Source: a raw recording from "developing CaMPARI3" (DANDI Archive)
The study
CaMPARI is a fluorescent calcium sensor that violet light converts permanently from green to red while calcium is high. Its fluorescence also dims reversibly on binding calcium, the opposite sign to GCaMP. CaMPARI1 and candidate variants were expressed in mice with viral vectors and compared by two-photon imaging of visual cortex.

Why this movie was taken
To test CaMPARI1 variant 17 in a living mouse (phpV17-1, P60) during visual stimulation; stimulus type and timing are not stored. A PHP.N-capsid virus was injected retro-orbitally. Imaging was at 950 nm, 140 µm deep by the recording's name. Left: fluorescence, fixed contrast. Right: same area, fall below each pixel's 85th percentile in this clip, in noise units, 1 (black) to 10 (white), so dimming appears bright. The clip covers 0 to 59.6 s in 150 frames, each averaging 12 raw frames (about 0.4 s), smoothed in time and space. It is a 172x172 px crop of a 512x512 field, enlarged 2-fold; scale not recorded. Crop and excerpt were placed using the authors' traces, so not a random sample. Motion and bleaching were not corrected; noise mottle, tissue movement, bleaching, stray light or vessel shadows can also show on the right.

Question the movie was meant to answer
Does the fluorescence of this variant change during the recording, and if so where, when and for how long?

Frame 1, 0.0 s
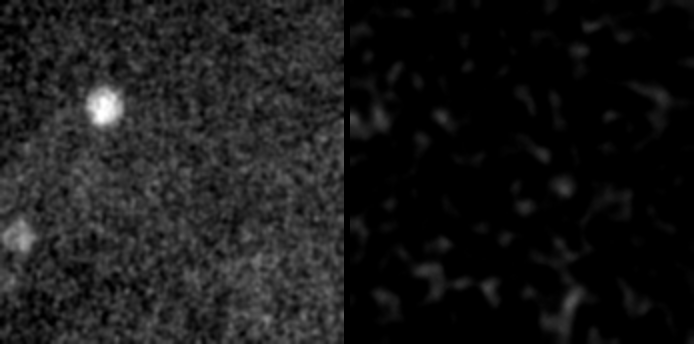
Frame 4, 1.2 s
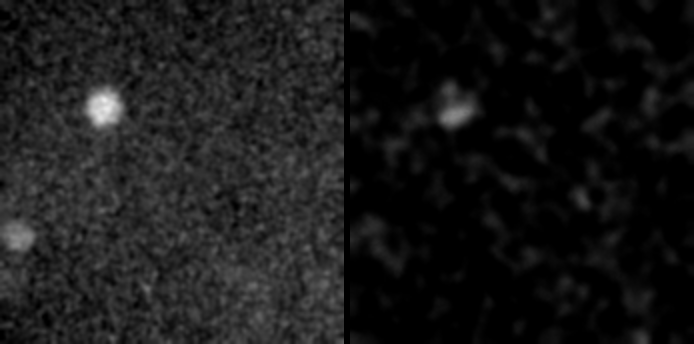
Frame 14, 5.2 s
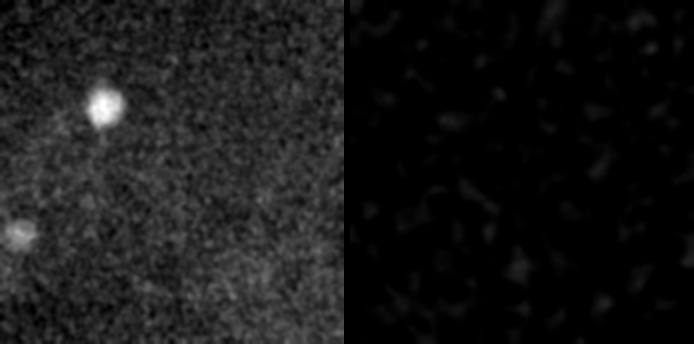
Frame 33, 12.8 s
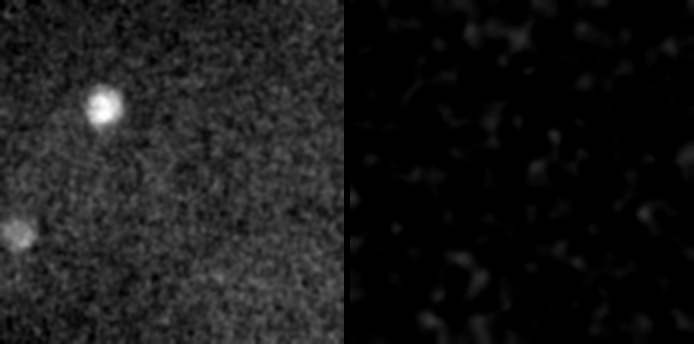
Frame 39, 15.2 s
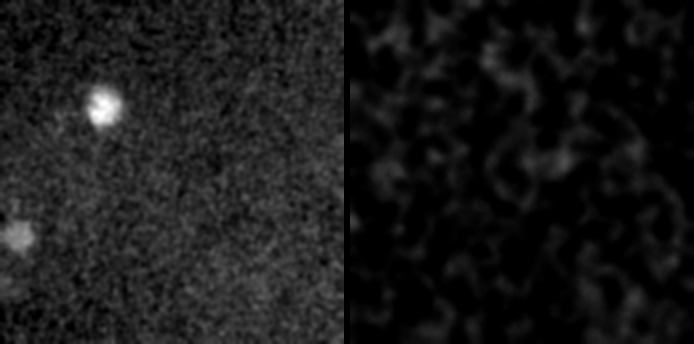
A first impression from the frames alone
Drop sizes four steps apart match, as orientation tuning would predict. Seen, if episodes are placed on an 8 s grid numbered 0-7: drops are about 19% (0), a few per cent (1), 13% (2), 24% (3), 15% (4), 9% (5), 12% (6) and 18% (7). Steps four apart have similar rank: 3 and 7 are large, 0 and 4 next, 2 and 6 smaller, 1 and 5 smallest. Established: many visual cortex neurons prefer an orientation and respond to both opposite directions of motion. Inference: if eight directions were shown in order at 45-degree steps, steps four apart share an orientation, and the smallest responses (1 and 5) lie at right angles to the largest (3 and 7), forming a smooth tuning curve. This is speculative: one value per step, an assumed stimulus order, and step 4 overlaps a probable depth shift. It would turn this clip from ambiguous dimming into a functional readout in vivo.

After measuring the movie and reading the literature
Neurons dim on an 8-second clock; tuning unproven
A mouse visual-cortex neuron dims on a regular 8-second schedule shared by all 12 bright cells measured in six recordings, but the claimed match between dips four steps apart rests on one pass and depends on the baseline chosen, so orientation tuning is not shown.

What cannot be settled comes first. Orientation tuning needs the same dip sizes on later cycles and a known direction order. The clip holds one pass, and the record stores no stimulus. Two tests that could be run went against the claim. Measured from the level just before each step, the four-apart correlation falls to 0.07-0.37, and with a published formula to 0.13-0.24, because step 3 has not recovered when step 4 starts. And after allowing for five natural pairings the match has p=0.09-0.18.

With one global baseline the reader's sizes do reproduce, and steps four apart correlate at 0.90-0.99, permutation p 0.02-0.06. So the observation holds for one way of measuring and fails for another.

The dips are real. This neuron loses up to about a quarter of its background-subtracted signal nearly uniformly across the soma, with small in-plane movement. A depth change remains possible in step 4.

The 8 s grid, which the reader assumed, is the strong part. Counted from the start of each recording, 12 of 12 bright cells in 6 of 6 movies from five mice reach their trough at 6.1-7.4 s of a 240-frame cycle. Pooled R=0.967, not reached by 1000 random offsets. In 4 of the 12 cells the rhythm itself is weak. Smoothing over 0.4 s, averaging 12 frames or choosing a clip around a dip cannot align phases to the acquisition clock; clip choice could inflate the largest dip. The calculation is for cells bright enough to measure in selected crops, not all neurons.

The background is locked too (R=0.94), so part of the locking may be neuropil or blood flow. In this clip that background moves by about 2%, far less than the soma. Visual drive through calcium is therefore the likely cause, but there is no unstimulated control.

The other movies offer little on tuning. Lag-4 similarity is positive in 6 of 11 of their bright cells; 10 of 11 exceed their shuffled median, but a simulated untuned cell does so 64.5% of the time and a tuned one 82.5%. The p values of 0.01-0.04 are thus too optimistic, and 4 of 6 all-ROI settings gave p near or above 0.1.

The nearest paper opened, PMC9871923, already reports dimming and orientation-selective V1 cells with CaMPARI1, using eight directions, 4 s on, 4 or 8 s gray, five repeats. 40 cycles of 240 frames nearly fill the 9640 here, so the same protocol is a fair inference. What is left as new is only the use of new variants. The tuning reading stays possible, at about 40%; my full novel case, 35%.

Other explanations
(1) Trial-to-trial variability plus incomplete recovery between steps, with the four-apart match by chance: about 45% for the sizes. For: local-baseline failure, biased lag-4 control. Against: the global-baseline match. (2) Motion or depth setting the sizes: about 10%. For: a process appears below the soma in step 4; dip against displacement r=0.50. Against: dips nearly uniform across the soma (0.77-0.84 in step 3), small in-plane shift, flux against process brightness r=0.14. Axial motion not excluded. (3) Network state or a field-wide cause such as neuropil calcium, blood-vessel dilation or screen light. For: the dark half of each field is phase-locked too, R=0.94, troughs 5.6-6.9 s, and cells dip together in rec_15979802. Against as the cause of the soma dips: background swings about 2% in this clip with only 0.08 of its power at 8 s, while the background-subtracted soma falls up to 25%. Light leak would raise, not lower, the signal. About 5% as main cause here.

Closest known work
Nearest: PMC9871923 (opened): CaMPARI1 and CaMPARI2 in mouse V1, 8 directions, 4 s plus 4 or 8 s gray, 5 repeats, negative dF/F at 950 nm; 'tuned' and 'oriented' cells by ANOVA; the Figure 4A caption names example traces from such cells. Same: sensor family, sign, wavelength, frame rate, probable protocol. Different: published sensors, not variant 17, locally injected virus, known directions and repeats. Left as new: only that cells expressing variants 9, 15 and 17 delivered systemically show trial-locked dimming. PMC6202339 (opened): CaMPARI2, 8 directions, 4 s plus 8 s blank, orientation selectivity index. PMC10570384 (opened): same stimulus; 4 s plus 4 s with jGCaMP7s; AAV-PHP.N CaMPARI2. PMC6448874 (not opened): orientation tuning in mouse V1 by GCaMP.

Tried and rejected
Onsets, radii, baselines; detrend orders; leave-one-movie-out lag 4, p 0.002-0.13; all ROIs: 4 of 6 settings p 0.098-0.30, 2 of 6 p 0.015-0.039; alternative pairings; motion, profile, saturation. A 241-frame trial (9640/40) was my first guess; 240 fits better (R 0.939 against 0.967). Per-movie best periods were 7.35-8.1 s, so one movie (rec_15979782, 7.35) disagrees within its clip. ROI choice differed slightly between; a check covers both. A simulated control showed the lag-4 count is biased. My first draft called this test support without that control; I have lowered it. Missing tests: later cycles of this cell, the direction sequence, an unstimulated recording, axial motion.

